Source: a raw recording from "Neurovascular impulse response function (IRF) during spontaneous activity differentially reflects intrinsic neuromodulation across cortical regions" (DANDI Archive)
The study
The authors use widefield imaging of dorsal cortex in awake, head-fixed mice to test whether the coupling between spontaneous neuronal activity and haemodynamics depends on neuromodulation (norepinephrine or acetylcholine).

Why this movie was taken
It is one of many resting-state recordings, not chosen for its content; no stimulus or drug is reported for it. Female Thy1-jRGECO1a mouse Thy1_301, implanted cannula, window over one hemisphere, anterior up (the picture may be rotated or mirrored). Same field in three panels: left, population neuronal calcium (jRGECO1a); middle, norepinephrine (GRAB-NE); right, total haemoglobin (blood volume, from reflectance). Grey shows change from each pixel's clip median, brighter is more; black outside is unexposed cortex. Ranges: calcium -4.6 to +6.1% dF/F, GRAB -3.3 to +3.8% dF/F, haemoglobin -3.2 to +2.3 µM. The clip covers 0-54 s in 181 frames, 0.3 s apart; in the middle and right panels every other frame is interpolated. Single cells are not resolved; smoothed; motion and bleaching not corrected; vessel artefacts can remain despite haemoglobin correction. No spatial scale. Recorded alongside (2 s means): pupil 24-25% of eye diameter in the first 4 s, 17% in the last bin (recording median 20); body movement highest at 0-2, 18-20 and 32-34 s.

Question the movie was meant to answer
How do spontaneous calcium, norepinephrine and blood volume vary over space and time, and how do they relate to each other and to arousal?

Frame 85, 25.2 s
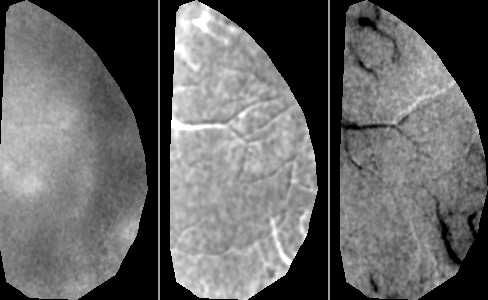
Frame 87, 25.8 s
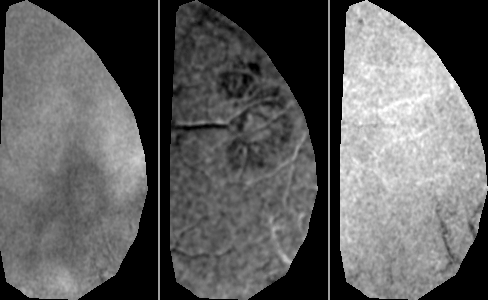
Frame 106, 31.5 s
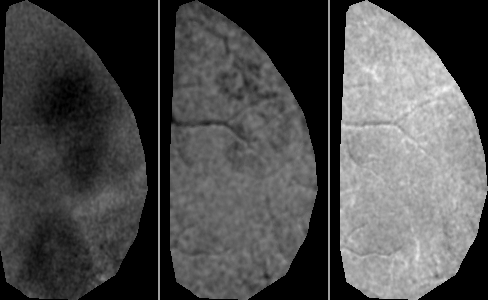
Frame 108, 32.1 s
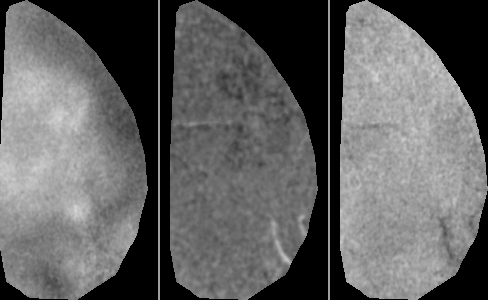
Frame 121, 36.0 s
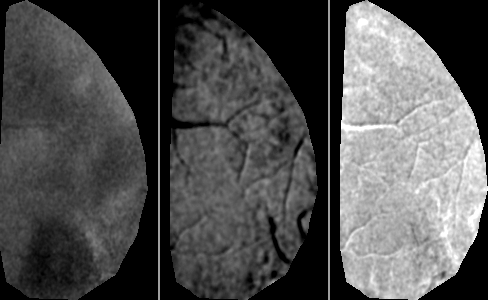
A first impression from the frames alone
A single Y-shaped vessel may report visual cortex activity about a second later, including its silences. In the frames this forked vessel has low haemoglobin at 23.1, 39.9 and 46.2 s, shortly after visual silences at 21.6-22.2, 38.4-39.6 and 44.4-44.7 s. It is high at 30.6, 38.4 and 53.7-54.0 s, after visual or nearby bursts at 29.1, 37.5 and 53.1 s. It often moves independently of the medial trunk. Established: pial arterioles dilate after local activity. Inference: this is probably an arteriole supplying visual cortex, and its tone may fall during spontaneous silences as well as rise after bursts. Early frames (4.5, 10.8 s) do not fit well because the whole cortex is then low, and the 23.1 and 39.9 s samples are interpolated.

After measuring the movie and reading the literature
Branching vessel lags cortex-wide bursts, not vision alone
In two of two recordings with a comparable view of one awake mouse, blood in a small branching vessel at the back of the brain rose about a second after bursts of cortical activity, but visual cortex was not shown to predict this any better than the cortex as a whole.

The tests that would settle the claim could not all be run: all recordings of this mouse, raw reflectance and oxygenation were not available, so vessel type and cause are untested. Of those that ran, the test for a local link to visual cortex came out against it.

The forked vessel is real. It forms the same tree in 2 of 2 comparable recordings of one mouse, swings by about 0.4 µM against surrounding tissue, loses this when the mask is moved sideways, and does not follow image shift. All 7 quoted vessel states have the right direction, and 6 of 9 quoted calcium times fit; the 44.4-44.7 s silence does not.

A lagged link exists in 2 of 2 recordings. With slow trends removed, the vessel follows V1 calcium by 1.2-1.8 s (r 0.34 and 0.41-0.43); none of 400 pooled time shifts did as well. Without the filter, which I adopted after looking, the main clip gives only r 0.13.

The link is not shown to belong to visual cortex. Whole-cortex calcium correlates at least as well (0.49 and 0.45), V1 ranks at the 52nd percentile of the pooled map, and V1 adds nothing to anterior cortex (p 0.55). Some results go the other way: V1 is the better 8-lag predictor in 1 of 2 clips, anterior cortex adds nothing to V1 either, and in the second clip the best-matching pixel lies beside the vessel. A local share is therefore not excluded.

Falls after silences are not established: 0 of 2 clips pass the null at 1.2 s, and bursts pass clearly in 1 of 2. Vessel content does rise across quintiles of whole-cortex calcium in both clips; across V1 quintiles it is uneven in the main one.

Movement and whisking accompany the calcium and precede the vessel's rise, but this was not tested for significance or separated from calcium. The vessel hardly follows whole-window haemoglobin. It may be an arteriole, vein or dural vessel; it seems to cross another vessel and is not visible in the blockade session.

Could processing produce this? Interpolation fills alternate haemoglobin frames, so I used measured ones, and lags are known only to 0.6 s. The vessel mask was made without calcium. Haemoglobin correction could couple the channels, but leakage at the vessel was negligible at zero lag. A 54 s excerpt with clip-median subtraction and a high-pass can inflate or hide coupling; the repeat argues against chance, not against a shared processing effect.

The nearest paper opened, PMC7758068, reports a 1.16 s lag at rest. What is new is only this vessel as an example.

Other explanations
Vessel-identity rivals overlap with the best explanation, so probabilities do not sum to 1.
1. Arteriole reporting visual cortex locally: for, lagged r 0.34-0.43, the replicate's best pixel beside Y, higher V1 R² in 1 of 2 clips. Against, main clip peaks medially, pooled V1 at the 52nd percentile, no gain over anterior calcium. Probability 0.15.
2. Dural or other non-pial vessel: for, a horizontal vessel appears to cross Y in frame 165 while Y is not bright, Y is not visible in the blockade session, weak link to the arterial arcade (r 0.17-0.27, arcade leading). Against, published dural vessels mostly constrict and meningeal HbT falls at locomotion. Depth untested. Probability 0.3 as identity.
3. Vein: branches converge on the posterior edge. Oxygenation, needed to decide, is not in the movie. Probability 0.3 as identity. A different large posterolateral vessel falls at bursts (r -0.63, -0.58).
4. Motion, interpolation, processing or display artefact: single-peaked tree, no link to edge shift, measured neighbours agree, calcium leakage at the vessel r -0.05 and 0.10 at zero lag. Raw images not available. Probability 0.05.
5. Chance or rhythmic alignment in 54 s: opposed by 0 of 400 pooled shifts and the repeat; but the high-pass was adopted after the weak unfiltered main result. Probability 0.15.

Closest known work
Nearest: PMC7758068 (opened in passages): awake-rest HbT lags multi-unit activity by 1.16 s, peak r 0.24; arterioles dilate with whisking. Same: lag, sign and link to small movements. Differs: electrodes, vibrissa cortex, regional HbT for the lag. Left as new: only that one unidentified vessel over posterior cortex shows this lag in two recordings.
PMC4922613 (opened in passages): haemodynamics over mouse visual cortex is local plus a large global part correlated with pupil. Same: global part over visual cortex. Differs: stimulus, no calcium, no single vessel.
PMC11931294 (opened in passages): draining and meningeal veins lose HbT at locomotion onset. Resembles the posterolateral vessel, opposite to Y.
PMC4181491 (opened; meeting abstract): most dural vessels constrict in locomotion, a few dilate, pial vessels dilate.
PMC10592480 (opened in passages): widefield neural activity is followed by HbT in almost all regions.
PMC6284571 (opened in passages): global calcium waves and haemodynamic patterns.
PMC11177117 (opened in passages): a related widefield imaging method.

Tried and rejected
Not run or not possible: all recordings of the mouse, raw reflectance, oxygenation, vessel depth, a significance test or partialling for movement, a test of the difference between global and V1 correlations, other mice.
Unfiltered correlation was tried first: V1 r 0.13 in main; slow trends then led me to high-pass at sigma 6 s, a choice made after seeing that result. This can also create negative side lobes.
Mismatched recordings gave maxima of 0.34 and 0.42, at negative lags.
Response functions trained in one clip and tested in the other: r 0.22-0.23 (global), 0.14-0.20 (V1).
After regressing out global calcium no significant V1 peak remained (main 0.21 at 4.8 s, p 0.09; replicate 0.25 at 2.4 s, p 0.28); under Y the main clip kept a late 0.27 at 4.2-4.8 s (p 0.013), not repeated (p 0.80). The best residual pixel was medial in main (0.51) and not significant in the replicate (p 0.55).
Joint regression at 1.2 s: V1 -0.06 and 0.00; global 0.39 and 0.25; posterolateral vessel -0.22 and -0.34.
The blockade session gave r 0.34 (global) and 0.40 (V1) at the registered place but with no tree visible, so it is not counted either way.
GRAB to Y: r at most 0.30.

